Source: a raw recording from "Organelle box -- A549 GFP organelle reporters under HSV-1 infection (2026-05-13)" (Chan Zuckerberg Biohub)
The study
Live A549 human lung adenocarcinoma cells, each well carrying one GFP-tagged organelle marker, were left uninfected or infected with mCherry-tagged herpes simplex virus 1 (HSV-1) at MOI 3 and imaged on a spinning-disk confocal.

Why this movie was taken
It is one of 16 infected fields (well C2) for the MAP4 marker; 8 uninfected fields (well D2) are the control. The collection pairs organelle reporters with label-free, viral and DNA signals; this field was not chosen for what it shows. Four panels of one field: top left, GFP-MAP4 (microtubules), a maximum projection that may not span the cells' whole depth; top right, label-free phase, one plane; bottom left, the virus's mCherry, which fills infected cells, one plane; bottom right, Hoechst (DNA), one plane. There are 8 frames, at 0, 3, 6, 9, 12, 15, 18 and 21 h after virus was added; 0.352 µm per pixel. Cells can move, divide or detach unseen between frames. Contrast is fixed, fluorescence is shown with gamma 0.7, and the brightest parts can saturate. Bleaching, drift and focus are uncorrected. Fields of one well may overlap and are not independent replicates.

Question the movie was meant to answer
Do the microtubule reporter, cell shape, nuclear DNA stain and viral mCherry signal change over 21 h after virus is added, and if so when and in which cells?

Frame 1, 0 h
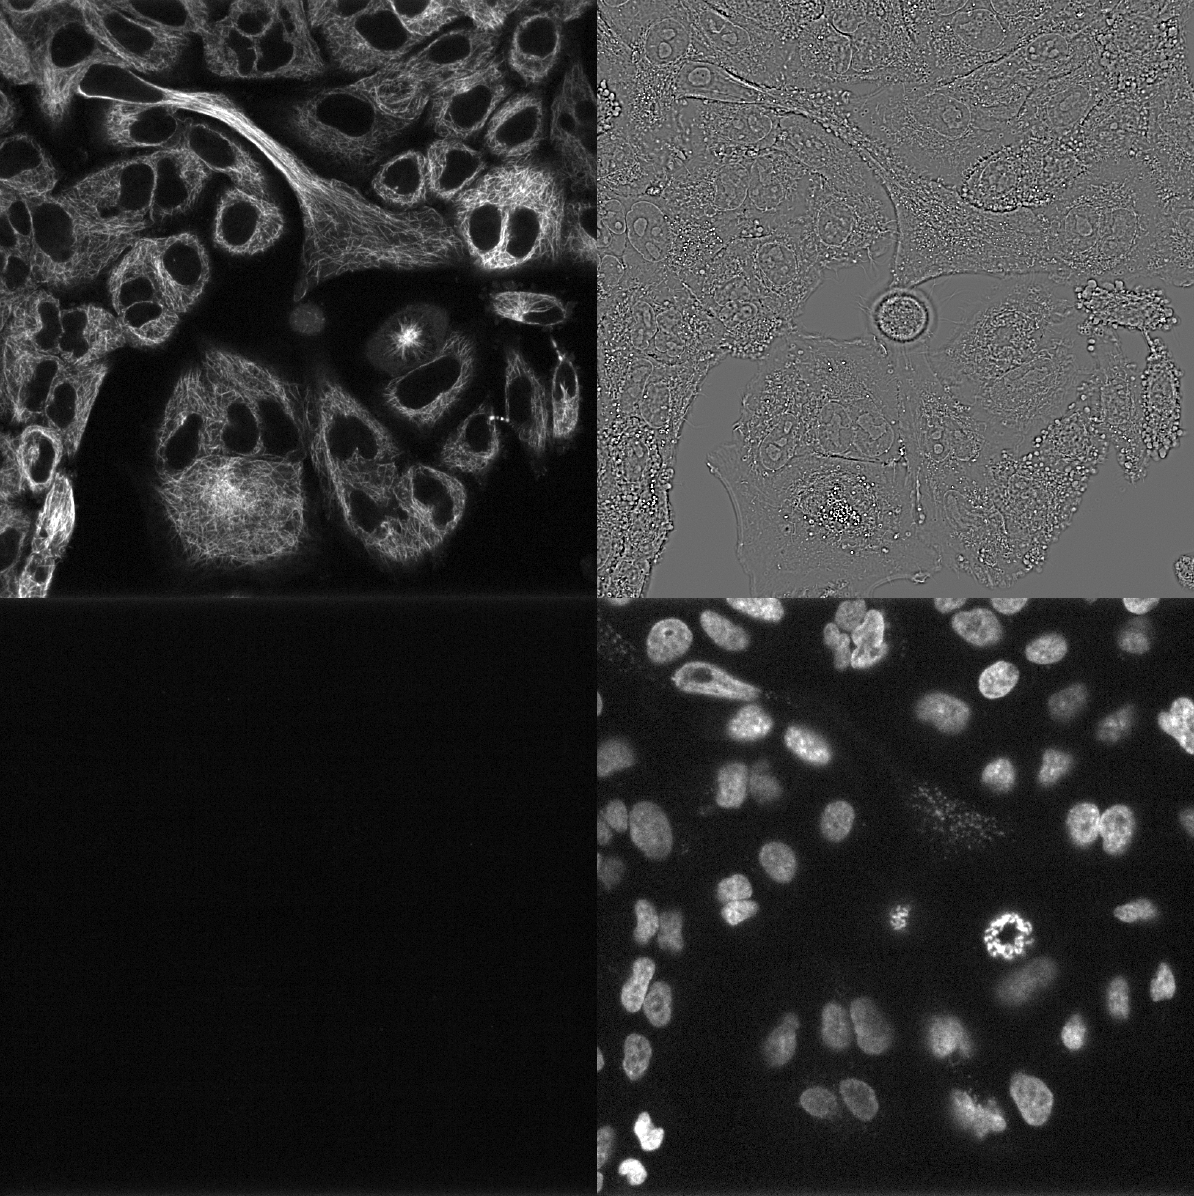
These A549 epithelial cells depend on microtubules, hollow tubulin polymers that carry cargo, position organelles and support cell shape. MAP4 binds along them and stabilises them, so GFP-MAP4 reports both the array and how much MAP4 is bound to it. In other studies, incoming HSV-1 capsids ride dynein along microtubules to the nucleus, where viral DNA is transcribed and replicated and host chromatin is pushed aside; later the microtubules reorganise. The experiment asks whether and when this happens in each cell, with mCherry marking productive viral expression.

At 0 h no cell shows mCherry above background, as expected before viral genes are expressed; this cannot tell us which cells have taken up virus. Most cells are in interphase, spread in patches with open gaps, with fine MAP4 networks surrounding dark, MAP4-free nuclei. One long cell gathers its microtubules into dense parallel bundles along a stretched process, and several cells appear to have two or more nuclei. The culture is cycling: one cell has a ring of condensed chromosomes around a MAP4 aster, probably prometaphase viewed along the spindle axis, though a monopolar spindle is possible. A rounded cell nearby, with clumped DNA and weak, diffuse MAP4, could be mitotic or dying. These differences precede any visible infection, so they are the baseline.

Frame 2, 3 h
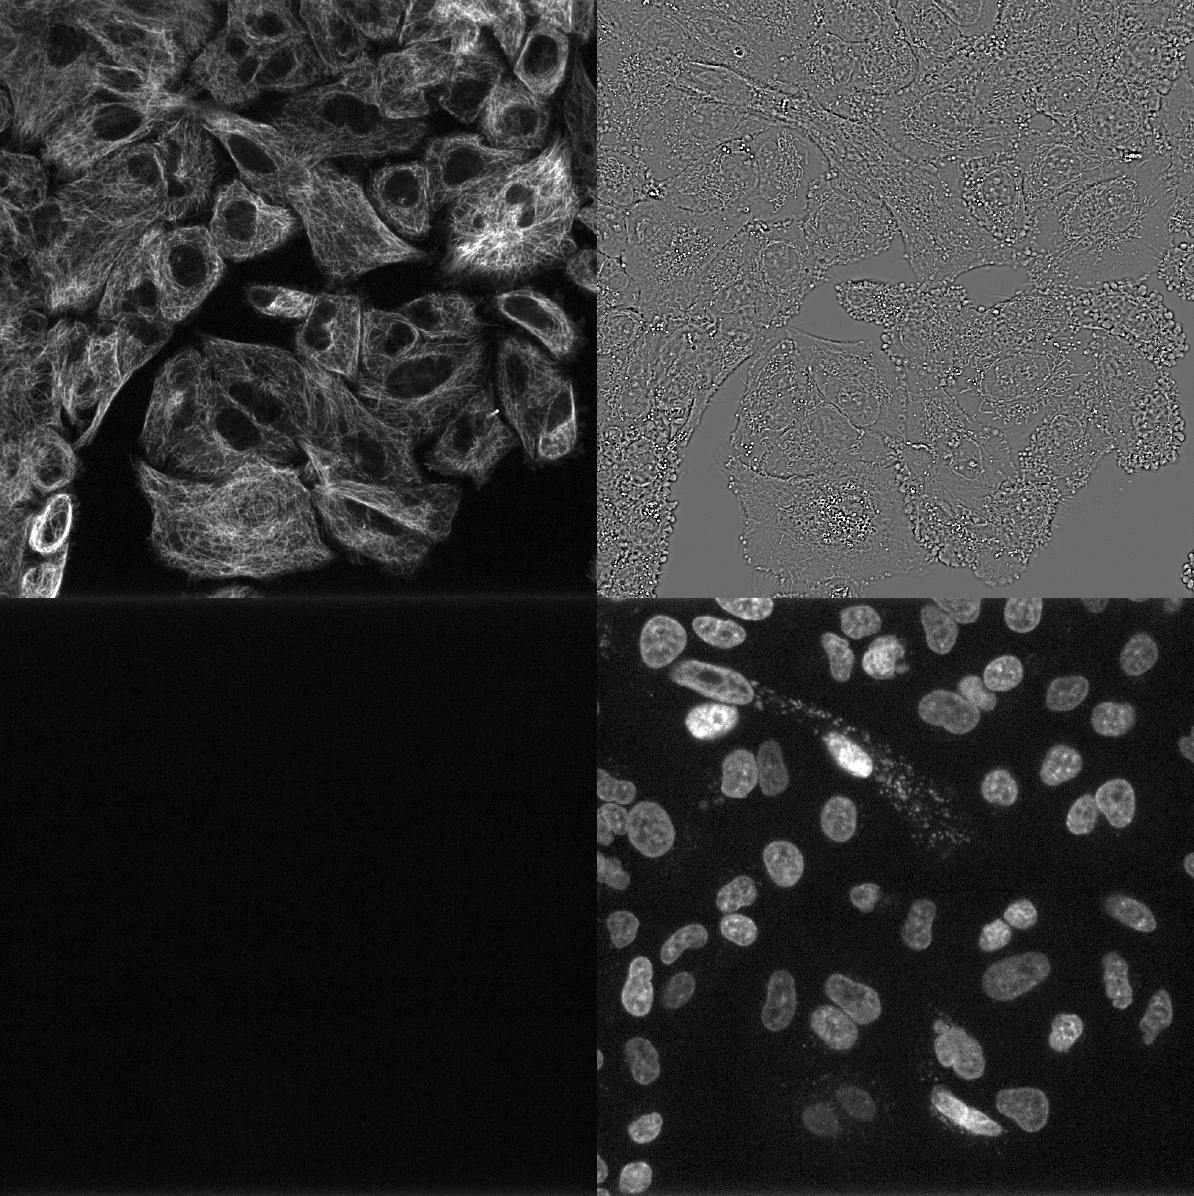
The culture is still growing and spreading, with almost no sign yet of productive infection: mCherry stays at background in nearly every cell, with at most a trace, about one grey level, in the outline of one very large cell. Virus may have entered the others, but its tagged protein has not accumulated to visible levels. The prometaphase cell has probably divided, since its chromosome ring is gone and two small, adjacent interphase nuclei lie there, inside MAP4 networks; this makes a persistently monopolar spindle unlikely. The other rounded cell probably divided too, rather than died: two spread cells with intact nuclei now occupy its place, though neighbours could have moved in.

Many cells have flattened into the gaps, and their MAP4 filaments run farther toward the edges and across the nuclei, although a lower focal plane could add to this. The long cell's dense bundle has loosened. Hoechst puncta along its process are clearer, but they were present at 0 h, so they are not new viral DNA; mitochondrial nucleoids are one possibility. Two nearby nuclei brightened, for unknown reasons.

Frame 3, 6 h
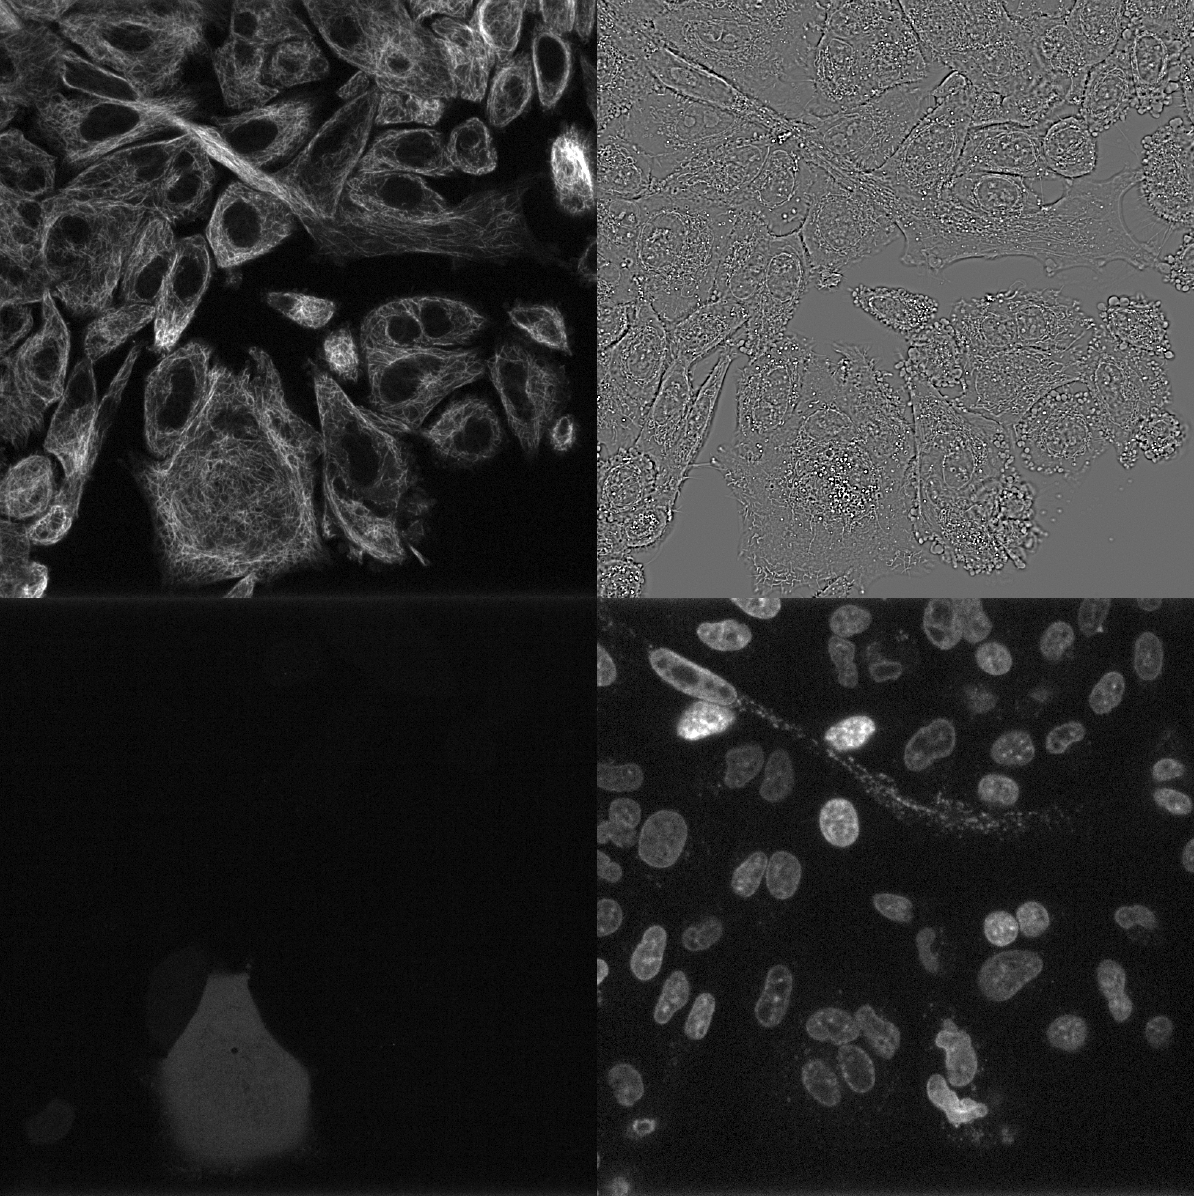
Productive viral expression has now become visible, and it is uneven: mCherry fills one very large cell strongly, an adjoining cell and a small distant one faintly, and at least four others only just above background, while most remain at background. Differences in viral dose or entry timing could explain this. The bright cell's MAP4 filaments still run in fine whorls and toward its edges, so detectable viral expression precedes any gross microtubule collapse here. Two nuclei lie well inside it, with intact Hoechst outlines; their sharper signal may reflect focus. A nucleus of one barely positive cell already has a dim, Hoechst-poor hollow, possibly early viral replication displacing chromatin. A boundary with the large cell's upper neighbours is no longer clear, and mCherry extends to where their nuclei lie, so fusion is possible, but migration or overlap could look the same.

The long cell has rebundled its microtubules behind a broad advancing sheet, with Hoechst puncta following the process. Several cells without clear mCherry have contracted. One beside the bright cell has a distorted nucleus and ragged, blebbed edges, suggesting injury or death, but its infection status is unknown.

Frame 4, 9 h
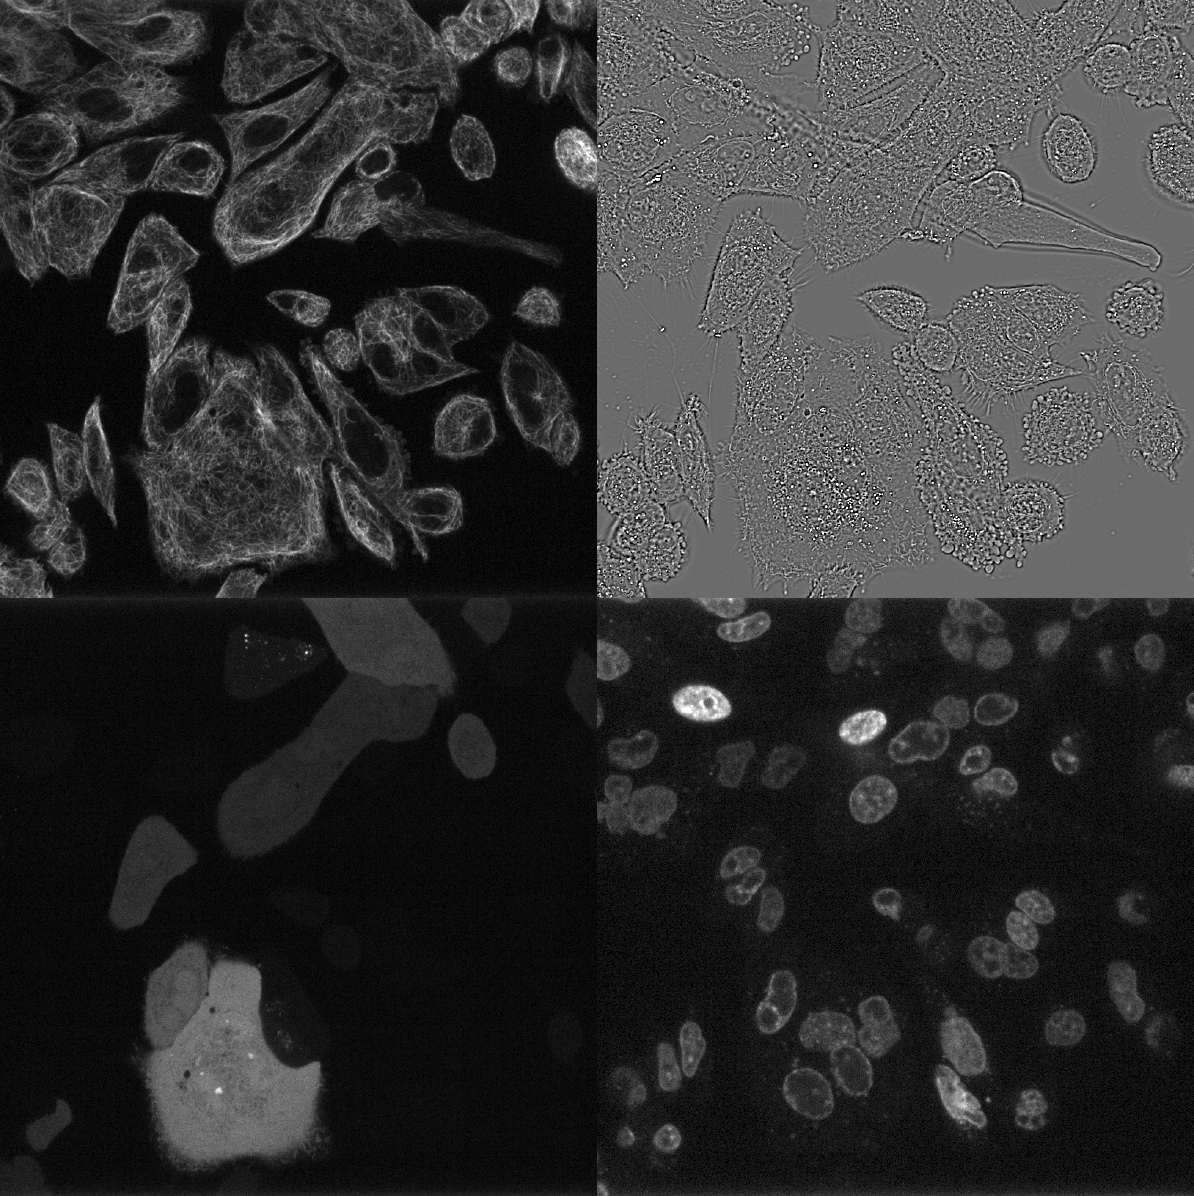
Viral protein expression strengthens and spreads, and neighbouring cells have probably begun to fuse. An elongated body now holds four nuclei in one continuous MAP4 network at a single mCherry level. At 6 h this area held separate cells with their own MAP4 outlines, one barely mCherry-positive and its neighbour at background, so a shared cytoplasm fits better than simultaneous onset, though movement between frames leaves this unproven. In other work, HSV-1 rarely fuses cells unless certain viral genes are altered (PMC5962101).

mCherry also rises in the large cell and its adjoining neighbour and now clearly fills the cell above the elongated body and a small isolated oval cell. Such staggered onset fits differing dose or entry timing. Two weakly positive cells contain bright mCherry puncta, perhaps viral assemblies or endocytosed material.

Sharp mCherry steps separate the large cell from both flanking neighbours, arguing against fusion with them; at least three nuclei still lie within its signal. Some nuclei there and in the elongated body have brighter Hoechst rims and dimmer centres, consistent with viral replication displacing chromatin. MAP4 networks remain filamentous.

The long cell's dense bundle and most of its Hoechst puncta have gone, leaving a tapered, mCherry-negative process; a blurred strand in phase suggests that the cell lifted and retracted. Many cells contract and gaps widen, not only in strongly positive cells. The supposedly dying cell still has blebs and an irregular, bright nucleus, but keeps its MAP4 network, so death is not established.

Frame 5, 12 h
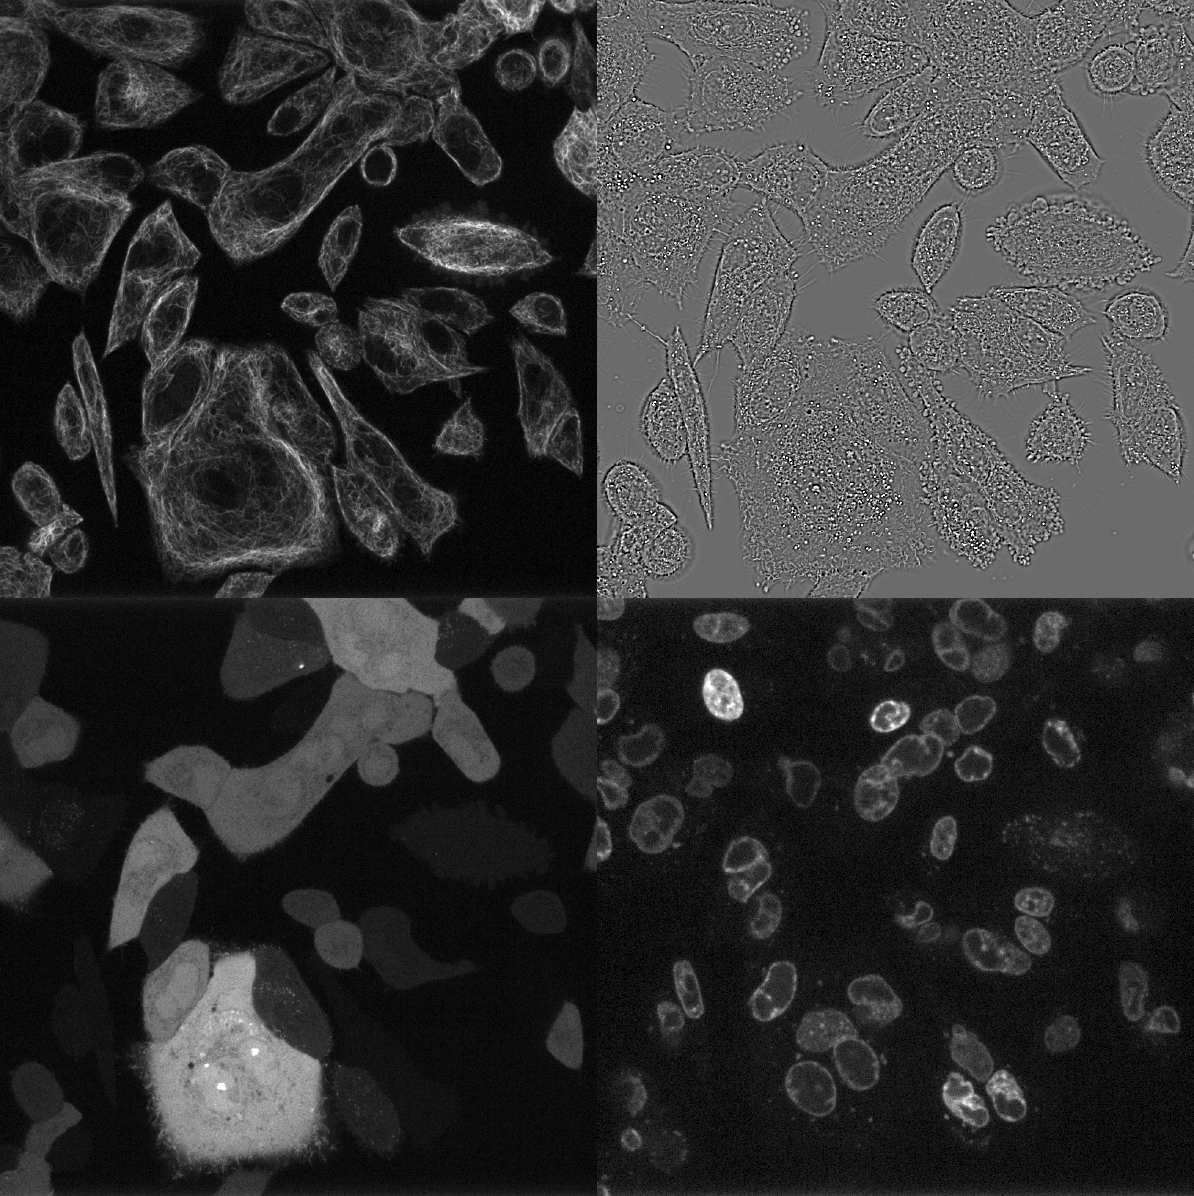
Viral expression has now spread through most of the field, and the most advanced cell is reorganising its interior. Strongly positive cells brighten and many former negatives gain faint mCherry, as expected if infections started at different times or doses. Sharp steps still bound the large cell, again arguing against fusion with its flanking neighbours.

In that cell, MAP4 filaments now sweep in curved bundles around a sparser centre containing nuclei, where a fine mesh stood at 9 h. This fits later microtubule reorganisation, though focus may contribute. Its mCherry clusters have enlarged over two nuclei, and puncta arc beside a third; nuclear and cytoplasmic viral assembly are possible, but the tagged protein is unknown. More nuclei across the field show Hoechst rims around dim centres, consistent with replication displacing chromatin.

Where the tapered process lay, a spindle-shaped body has dense MAP4 bundles and Hoechst puncta but no clear nucleus in this plane. The long cell's process probably retracted into it; its mCherry is only faint, so strong viral expression is not required.

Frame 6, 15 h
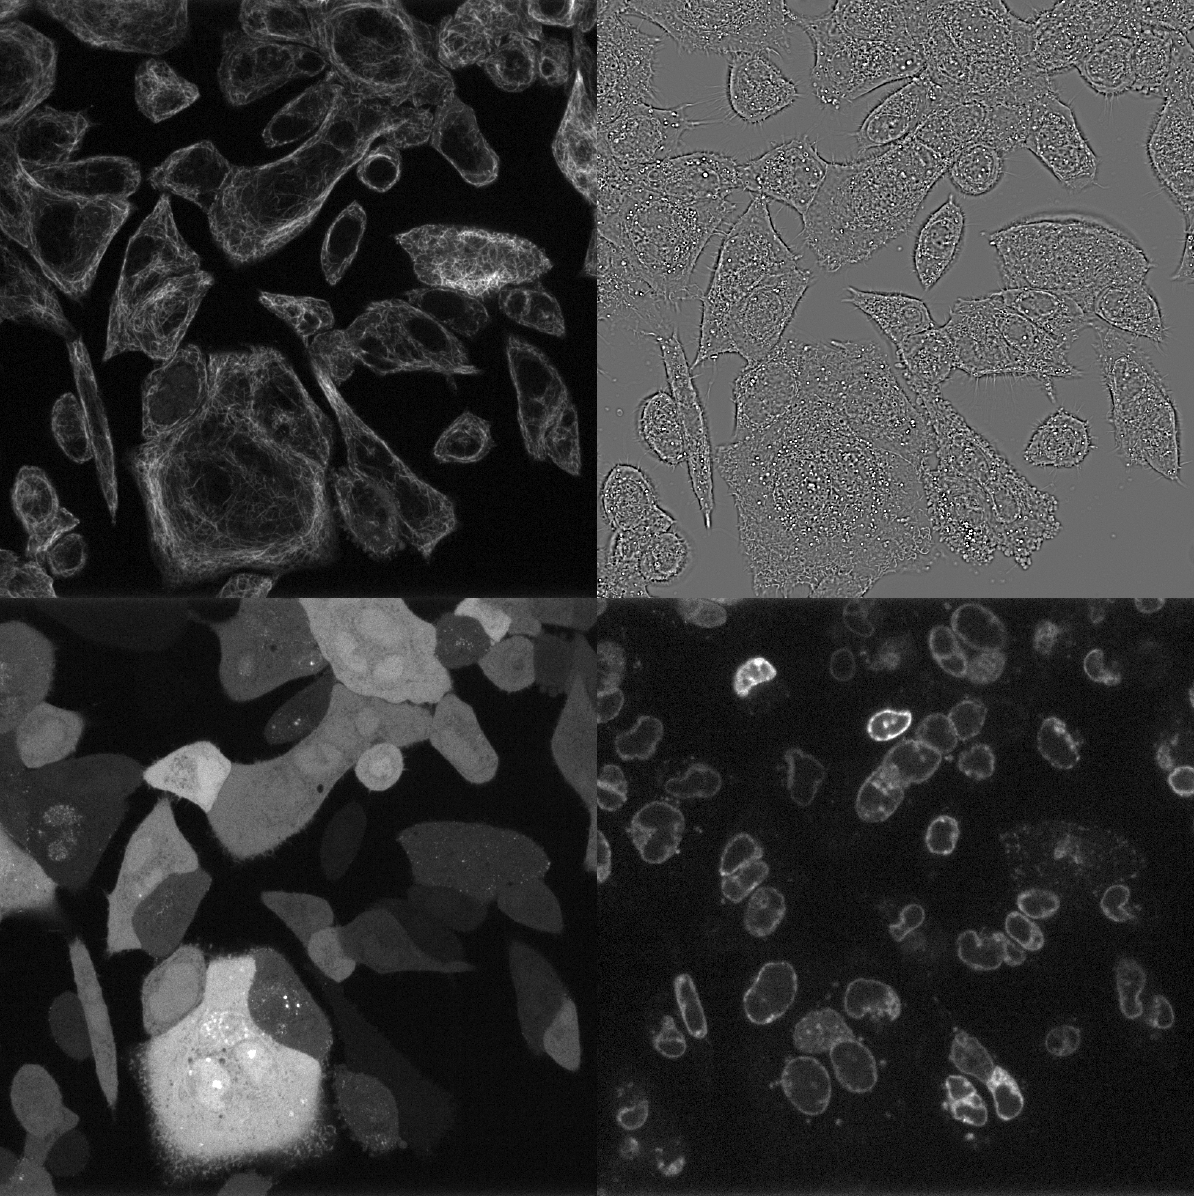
Infection is advancing asynchronously: viral protein builds up in cells that lagged, and some infected cells start to lose ordered MAP4. The cell adjoining the elongated cell brightens sharply and the slender cell goes from faint to clearly mCherry-positive, which suggests fast accumulation once expression takes hold.

Nuclei are now prominent sites of mCherry. Several in the upper and elongated cells outshine their cytoplasm, while weaker cells carry puncta over their nuclei. In one small oval cell, the nucleus already had a Hoechst rim when mCherry was barely visible, and mCherry puncta now appear, so chromatin displacement may precede visible viral protein. Nuclear assembly is possible, though the tagged protein is unknown.

Microtubule responses diverge. The large cell keeps peripheral MAP4 bundles around a sparser centre, but its rounded flanking neighbour has exchanged nuclear filaments for a smooth GFP haze, as if MAP4 had entered the nucleus. The isolated oval cell and the weakly positive, blebbed cell also become hazy, the latter at about a third of its earlier MAP4 signal. MAP4 release or microtubule disassembly could explain this; in other work, HSV-1 ICP0 dismantles microtubules (PMC2882321).

The spindle-shaped body has smoothed its ragged margin, respread and loosened its bundles as mCherry rises, so its contraction was reversible. Conversely, a cell at or barely above mCherry background, with a bright, now indented nucleus, has contracted to about half its area, so rounding alone does not report viral expression.

